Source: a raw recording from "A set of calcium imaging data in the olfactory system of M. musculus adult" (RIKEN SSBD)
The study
Two-photon GCaMP imaging in living adult mice of olfactory sensory neurons (OSNs) and mitral/tufted cell dendrites under controlled nasal airflow and odor presentation. Across series, airflow rate, odor, dilution and periodic versus continuous airflow vary.

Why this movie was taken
It is one trial of a series on mechanosensory (airflow) responses. It films OSN cell bodies in the olfactory epithelium (GCaMP variant not recorded). The site and an unnamed odor are inferred from the folder name "OE_odor". Artificial sniffing, about 0.6 s per cycle, is inferred. Stimulus times are not recorded; odor onset near 49 s is inferred from sampled trials of the series. Both panels show the same 509 x 24 µm strip. Top: gray fluorescence, lightly smoothed. Bottom: dF/F against the 42-47 s mean, blurred; black no change, red to yellow to white increases (white +90% or more), blue to cyan decreases. Frames are 0.106 s apart, each averaging 3 scans, covering 30.0-59.8 s of a 60 s recording. There is no motion or bleaching correction, detector offset is not subtracted, and airflow may move the tissue.

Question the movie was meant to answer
Does calcium in OSN cell bodies change during artificial sniffing and around the probable odor period, and if so, when and in which parts of the strip?

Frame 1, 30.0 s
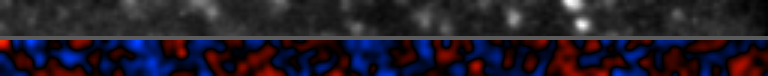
The system is the olfactory epithelium of a living mouse, where olfactory sensory neurons (OSNs) meet the airstream. Each OSN sends a dendrite to the surface, its cilia lie in mucus, and its axon runs to the olfactory bulb. Known from other work, each mature OSN typically expresses one odorant receptor, so an odor recruits only a subset of cells. Receptor binding raises cAMP through Golf and adenylyl cyclase 3, opening cyclic nucleotide-gated channels; calcium-activated chloride current adds depolarization. The resulting spikes open voltage-gated calcium channels in the cell body, which is probably much of what somatic GCaMP reports. Some OSNs also respond to airflow pressure, apparently through the same cAMP cascade, so sniffing alone could drive them before the probable odor near 49 s.

At present the OSNs show no convincing response. A few compact, bright spots, probably cell bodies with more GCaMP or higher resting calcium, stand out from dim tissue. Against the 42–47 s reference, small rises and falls are intermixed along the strip and do not pick out these bright cells. That fits baseline fluctuation, largely photon noise in dim tissue, and one frame cannot reveal whether calcium follows the sniff cycle.

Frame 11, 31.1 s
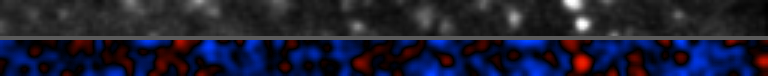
Most OSNs remain at baseline over this roughly two-sniff interval. In the dim epithelium, small rises and falls rearrange from one moment to the next without following cell outlines, as expected of noise rather than calcium signals, which GCaMP would hold for several frames.

The possible exception is the brightest compact OSN. It is modestly above its 42–47 s level at 30.3–30.5 s, close to it at 30.7 s, and more clearly above it at 31.1 s, while much of the surrounding tissue reads slightly low. Photon noise should be proportionally smaller in such a bright cell, so the rise deserves following. It could be spontaneous firing or airflow-driven calcium entry, and the 30.5 and 31.1 s highs lie about one sniff apart. Two highs cannot establish sniff locking, though, and slight focus shifts with airflow or later bleaching could also raise this cell relative to the reference.

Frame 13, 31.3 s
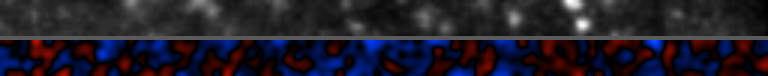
The brightest OSN does not sustain the rise flagged at 31.1 s. It is back near its 42–47 s level by 31.2 s, about a tenth of a second later, and shows no clear rise at 31.3 s. In OSN cell bodies, calcium clearance and GCaMP's release of calcium usually take several such frames, so this abrupt loss weakens the case for spike-driven calcium entry.

A brief shift of the tissue relative to the focal plane, probably from airflow or breathing, fits better. At 31.1 s this compact cell read high while much of the surrounding epithelium read low, and both differences faded together. The earlier suggestion of bleaching cannot explain such a quick reversal, though it could still act slowly across the recording.

The other OSNs show no sustained change. Weak rises and falls rearrange between frames without following cell bodies, so no sniff-driven response is evident here.

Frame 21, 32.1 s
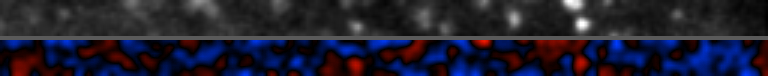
The brightest compact OSN rises again at 31.6 s, falls slightly below its 42–47 s level by 31.8 s, and is high again at 32.1 s. With the earlier highs near 30.4 and 31.1 s, this makes a rhythm of about 0.6 s, matching the inferred sniff cycle, so a sniff-paced signal is plausible.

Movement of the epithelium probably explains it better than calcium. When this cell brightens, much of the dim tissue around it reads low, and at 31.8 s the relation reverses. Small dimmer cells join in briefly, one at 31.6 s and another at 32.1 s. Each airflow pulse could nudge the compact cells into sharper focus while the background changes, whereas somatic calcium and GCaMP would usually decay over several frames. A small airflow-driven calcium signal remains possible beneath this, but no OSN builds or holds a rise.

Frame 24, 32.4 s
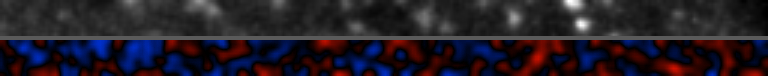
The brightest compact OSN completes another brief cycle. It is above its 42–47 s level at 32.1 s, higher at 32.2 s, weaker at 32.3 s and close to reference at 32.4 s. This peak comes about 0.6 s after the 31.6 s high, which strengthens the case for a rhythm at the inferred sniff period.

The cause is less clear. The rise spans about three frames and fades in steps, so it fits a small airflow-driven calcium signal somewhat better than the earlier one-frame drops did. Still, dim tissue farther along the epithelium reads low while this cell is high, then turns slightly high as the cell returns to reference. That opposite change again favors airflow or breathing shifting the focal plane, although noise contributes in such dim tissue.

Of the two smaller cells that read high at 32.1 s, one is back near reference at 32.2 s and the other by 32.3 s. No OSN holds a rise, so there is no sustained recruitment.

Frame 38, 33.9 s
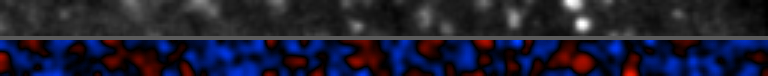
The OSNs still show no sustained calcium response, but the alternation between the brightest compact cell and its surroundings continues without a break. This OSN peaks near 32.9, 33.4 and 33.9 s, each time by roughly 10–14%, and returns to or below its 42–47 s level between peaks, as at 32.7, 33.2 and 33.7 s. The near-equal peaks at sniff-like spacing show a steady oscillation; the weak value at 33.0 s only catches one on its falling side.

Much of the dim epithelium reads low at 33.0, 33.4 and 33.9 s and is more mixed in between. A dip shared along the strip and reversed within about a quarter second is hard to explain by calcium in individual OSNs. The bright cell also looks rounder at its highs and slightly smeared at 33.7 s, so airflow or breathing probably shifts the tissue through focus. The other bright OSNs do not consistently join these highs, so recruitment by sniffing remains undemonstrated.

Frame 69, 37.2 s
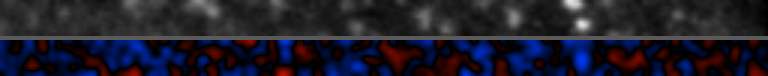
The brightest compact OSN keeps oscillating at the sniff period, and the epithelium as a whole shows no calcium response. This cell peaks by roughly a tenth above its 42–47 s level near 33.9, 34.6, 35.3, 35.8 and 36.5 s and a little less near 37.1 s, dropping to or below that level between peaks. Its distinct low at 37.2 s, when it also looks dimmer, is a trough that follows the 37.1 s high by one frame.

The successive highs do not decline much, so resting calcium is not draining from the cell over these three seconds, and bleaching is not evident either. A trough reached in about a tenth of a second is too fast for calcium clearance and fits the cell slipping out of focus. The surrounding tissue goes from mostly low at 33.9 s to more mixed at 37.2 s, repeating the opposite relation seen before.

Elsewhere, small rises such as those in dim tissue at 36.7 s do not persist or outline OSNs, so they are probably noise rather than airflow-driven activity.

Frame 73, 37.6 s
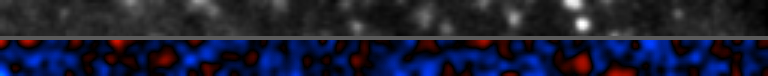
The brightest compact OSN swings from its low point back to a high within about 0.4 s. It is distinctly below its 42–47 s level at 37.2 s, close to it at 37.3 s, rises first along one flank at 37.4–37.5 s, and is clearly high across the cell body by 37.6 s. This high comes about half a second after the smaller one near 37.1 s, in keeping with the sniff-period rhythm, and its height matches the earlier peaks, so there is no sign of a falling resting calcium level.

A rise over several frames would suit spike-driven calcium entry, perhaps triggered by airflow. Yet its start at one edge suggests the cell also shifts slightly, and the surrounding epithelium again turns mostly low as this cell becomes high. Movement through focus therefore remains the likelier main cause. The neighbouring bright OSN does not clearly join, and no wider recruitment is visible.

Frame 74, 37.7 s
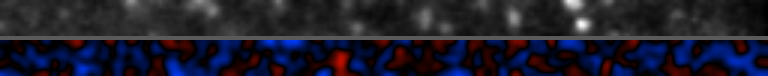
The brightest compact OSN loses its rise within a single frame: clearly above its 42–47 s level at 37.6 s, it is near that level at 37.7 s. Calcium clearance and GCaMP's calcium release usually leave a somatic signal lasting several such frames, so this abrupt drop weakens the case for spike-driven calcium entry that the gradual rise had allowed. As the cell falls, the surrounding epithelium changes from mostly low to a more even mix of rises and falls, the same opposite relation seen in earlier cycles. A brief shift through focus, probably driven by airflow or breathing, remains the better explanation.

The strongest rise now lies in dim tissue beside a small, faint OSN that read slightly high at 37.6 s. It does not outline that cell, and the cell itself looks no brighter, so noise or slight displacement is likelier than recruitment. The other bright OSNs show no clear response.

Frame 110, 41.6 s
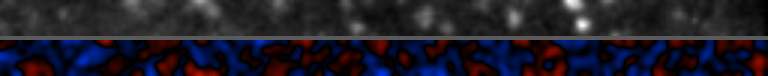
The OSNs show no sustained calcium response over these four seconds, and no cell body is recruited. The brightest compact OSN nevertheless keeps its sniff-period rhythm throughout: it rises by roughly 5–10% near 38.3, 38.9, 39.4, 40.0, 40.6 and 41.2 s and falls below its 42–47 s level between these highs, most clearly at 39.0 and 40.3 s. Its peaks come only slightly lower than before 37.7 s, so the oscillation has not stopped.

At 40.3 s, rises are more common in the surrounding epithelium while this cell is low, again consistent with a shift through focus. By 41.6 s, however, both the cell and much of the tissue read slightly low, so the opposite relation does not hold in every frame.

The largest fluctuations lie in dim tissue without a distinct cell body and rearrange from view to view. They are probably photon noise on top of the shared rhythm, leaving a quiet baseline with no demonstrated airflow-driven calcium response before the probable odor near 49 s.

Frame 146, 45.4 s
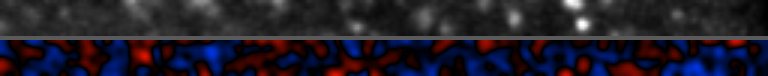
The OSNs stay at a quiet baseline, and no cell body shows an abrupt or large calcium rise. The brightest compact OSN goes on cycling at the sniff period, with highs near 41.8, 42.4, 43.0, 43.7, 44.3, 44.8 and 45.5 s. Between them it falls as low as about 13% below reference at 42.8 s, when it is slightly blurred, and lower still at 43.8 s.

At 42.8 s the adjacent bright OSN dips too, while much of the dim epithelium reads high; by 44.1 s the tissue is mostly low and the compact cell high. Two bright cells losing signal as their surroundings gain it fits a shift through focus, probably from airflow or breathing, better than calcium falling in both.

One small dim OSN behaves differently: it climbs slowly by about a tenth from a low near 42 s, without moving sideways. Slow spontaneous calcium or a small local focus change could do this.

From 42 s on, the tissue is compared with a mean that includes these same moments, so near-zero change is partly built in and says little about slow drift.

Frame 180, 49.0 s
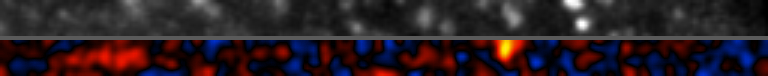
A subset of the epithelium now appears to respond, the first strong candidate for OSN recruitment in this movie. Between 48.3 and 49.0 s, a small patch against the flank of a moderately bright OSN rises by roughly half or more above its 42–47 s level. The tissue there brightens too, so a dim neighbouring OSN, or a process beside the known cell, probably gained calcium.

Focus shift explains this poorly: the other compact cells hold their positions, and the brightest OSN, modestly high at 46.0, 47.2 and 47.8 s, is near reference now. A very local displacement remains possible.

Farther along the strip, a broad dim region also rises, more weakly but more coherently than earlier noise. It may reflect several out-of-focus OSNs or their processes.

The timing fits the inferred odor onset, and the selectivity fits cells with suitable receptors. A pressure change accompanying odor delivery could also activate airflow-sensitive OSNs. Persistence over coming frames will test whether this is calcium.

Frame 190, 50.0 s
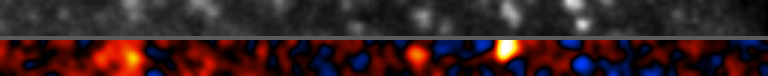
A selective, sustained calcium response is now building in the epithelium, meeting the persistence test set at 49.0 s. The patch beside the moderately bright OSN stays high throughout and passes the +90% display ceiling after about 49.5 s; its unclipped fluorescence points to roughly +110% by 50.0 s. The broad dim region also persists and strengthens to about +25–40%, with a hotter focus along one side, so several dim or out-of-focus OSNs probably contribute.

A third site joins later: a rise on the flank of another moderately bright OSN starts near 49.3 s, some three-quarters of a second after the patch, and reaches about +25% by 50.0 s. A weaker fourth rise, about +15%, appears over the same second in dim tissue roughly 50 µm from the broad region. Lower receptor affinity or slower odor access could explain these delays.

The signals outlast a sniff cycle without resetting, as expected if repeated spiking outpaces calcium clearance. The brightest OSN's dip at 49.8–50.0 s is another trough of its sniff-period rhythm; averaged over cycles it stays flat, so focus movement does not produce these lasting rises. Odor remains the likelier trigger, but a sustained airflow or pressure change at delivery cannot be excluded.

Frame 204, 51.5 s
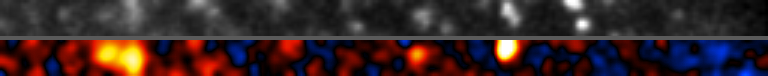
The responding epithelium goes on gaining calcium over about two and a half sniff cycles. The broad dim region separates into two neighbouring foci that strengthen to roughly 55% and 70% above baseline by 51.5 s, probably at least two dim or out-of-focus OSNs; the stronger focus follows an elongated streak below a moderately bright OSN and may be a process. The patch stays above the display ceiling, and its unclipped fluorescence still climbs, to about +140%. It now stands out as a body about as bright as its neighbour, as expected if a separate dim OSN has been recruited. The late third site also builds, from about +25% to about +35%, so calcium entry there still exceeds clearance.

The brightest OSN is low at 50.0 s, near reference at 50.3–50.8 s, low and dimmer again at 51.0 s, then recovers. Since the surrounding tissue reads mostly high during the 51.0 s dip, this is probably the focus rhythm, and the responders stay high through both phases.

The weak rise in dim tissue near the broad region reaches about +20% and holds across these cycles while comparable dim tissue elsewhere stays flat, so it is probably a fourth, smaller response.

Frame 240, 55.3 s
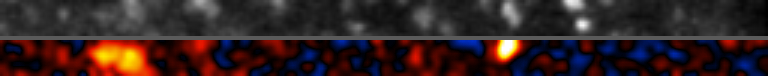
The responding OSNs pass their peak and then diverge. The patch beside the moderately bright OSN tops out near 52.4 s, at roughly +150%, and then begins to lose calcium; it still exceeds the display ceiling at 55.3 s, which hides a fall to about +110%. The paired foci are strongest around 51.6–52.7 s and ease more gently, to about +40% and +65%. The third site starts down earliest, from about 52 s, is at half its peak by about 54.6 s and is only slightly raised afterwards. The fourth, dim response also fades, to about half.

Starting last and fading first suits weakly driven cells, probably with lower receptor affinity or less odor access, where small losses of drive stop spiking. Known from other work, calcium–calmodulin desensitizes the cyclic nucleotide-gated channels, so adaptation could contribute, but so could falling odor concentration; without stimulus times, these cannot be separated.

As the dim fourth site fades, the elongated, moderately bright OSN beside it slowly brightens, to about +14%, so these are probably two cells with different time courses. The brightest OSN, averaged over its rhythm, stays near reference, so the response remains selective.

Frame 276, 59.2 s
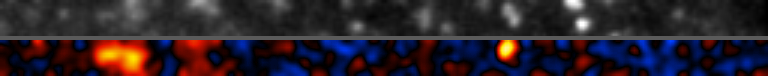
The strongest responder goes on losing calcium steadily, and the paired foci decline more slowly with it. The patch beside the moderately bright OSN falls from about +110% to about +70%, dropping below the display ceiling around 57 s, so by 59.2 s less than half its peak remains. The paired foci fluctuate, one dipping more around 57.3 s, and fall from roughly +65% and +40% to about +45% and +37%. The late third site decays from about +14% to about +6%.

A smooth fall over several seconds could mean spiking that weakens as odor clears or transduction adapts. It need not, because OSNs can clear calcium slowly: in isolated epithelium, calcium in wild-type dendritic knobs recovered with a time constant near 8.5 s after a pulse that raised cAMP (PMC2621343), though cell bodies may differ.

The elongated, moderately bright OSN beside the broad region moves the other way, edging up to about +17%, which supports a late, weak recruitment.

More of the surrounding tissue reads low by 58.5–59.2 s. Neither bleaching nor lasting defocus explains the responders' fall, because the brightest OSN, averaged over its rhythm, has not dimmed.

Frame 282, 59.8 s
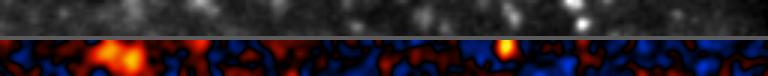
The strongest responding sites still hold raised calcium as the recording ends, about eleven seconds after the probable odor onset, but they are well down from their peaks. The patch beside the moderately bright OSN fluctuates by about a tenth from frame to frame, up at 59.4 s and smaller again at 59.8 s, around a level near 45% of its peak. These swings are no recovery. While raised, the patch carries a sniff-period ripple of about 6% of its signal, in step with and no larger than the brightest OSN's, so focus movement explains it without airflow-paced calcium entry.

The paired foci keep about 60–65% of their peak rise. Whether this reflects ongoing firing or slow calcium clearance cannot be told. The late third site is near baseline, while the elongated, moderately bright OSN beside the broad region remains raised by about 17%, supporting slight recruitment.

Overall, calcium rose in a few sites near the probable odor onset and peaked two to four seconds later, whereas sniff-locked somatic calcium was not demonstrated. Without stimulus times, odor and pressure cannot be separated, and full recovery was not recorded.

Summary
Olfactory sensory neurons (OSNs) turn odor binding, and in some cells airflow pressure, into cAMP signalling, depolarization and spikes. Somatic GCaMP probably reports mainly the calcium entering with those spikes.

From 30 to about 48 s, no OSN showed a clear calcium response; one small cell drifted up by about a tenth between 42 and 47 s. Throughout the recording the brightest cell fluctuated by about ±8% every 0.60 s, with constant phase and opposite to its surroundings. It was sharper when brighter, which suggests tissue moving through focus. A period this regular points to the imposed airflow rather than the animal's own breathing.

From about 48.5 s, calcium rose in a patch beside a moderately bright OSN and, slightly later and more weakly, in a dim region some 250 µm away. The patch reached roughly +110% at 50.0 s and peaked near +150% at 52.4 s. The dim region resolved into two foci that peaked at about +55% and +75% around 51.6–52.7 s. A third site joined near 49.3 s, peaked at about +35% near 51.5 s and was at half by 54.6 s. A fourth, dim site rose by about 20% and faded; an elongated OSN beside it crept up to about +17% late on.

All the main responders then declined, but the patch kept about 45% and the foci about 60–65% of their peak at the end. The brightest OSN and most of the epithelium showed no sustained rise, as expected if only cells with suitable receptors were recruited. Detector offset is not subtracted, so true changes in dim tissue are probably larger.

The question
The movie answers partly. Around the probable odor period, the answer is yes: a few sites rise from 48.5–49.3 s, peak at 51.5–52.7 s and fall slowly, with the strongest still raised at 59.8 s, against quiet frames at 30.0, 32.4 and 37.7 s. The patch probably is a separate dim OSN, since it becomes a distinct body about as bright as its neighbour; assignment of the other dim sites to particular cell bodies is uncertain.

For sniffing, no calcium change is demonstrated. The 0.60 s rhythm is better explained by focus movement; the active patch shows the same fractional ripple in the same phase. A small signal could hide beneath it. Elsewhere, OSN axon terminals do lock to the sniff rhythm (PMC7378796), so its absence here does not rule out sniff-locked input. Without stimulus times, odor cannot be separated from pressure at delivery, and one trial cannot show repeatability.

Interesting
1. The strongest responses arise in dim tissue, while the brightest OSN never holds a rise. Responders may have low resting calcium or lie out of focus; the bright cell may express another receptor, or be unhealthy with saturated GCaMP. The pattern is fairly certain, its cause is not. Test with volumetric imaging, an odor panel and forskolin, which should drive healthy mature OSNs.

2. The third site starts about three-quarters of a second after the patch and fades earlier than the stronger sites, while one moderately bright OSN climbs slowly as the others fall. Lower receptor affinity, poorer odor access or faster adaptation could explain the early fading. Confidence is moderate for the timing and low for the mechanism. Test with a dilution series, repeated trials and a photoionization record of odor.

3. The strongest sites fall so slowly that they are still raised eleven seconds after onset. This could mean continued but weakening spiking, lingering odor in mucus or slow calcium clearance; wild-type OSN knobs in isolated epithelium took about 8.5 s (time constant) to clear calcium after a cAMP-raising pulse (PMC2621343). The slow decline is clear; the cause is unknown. Test with longer recordings, timed odor removal, odor-free airflow steps and adenylyl cyclase 3 block, which would test cAMP dependence.

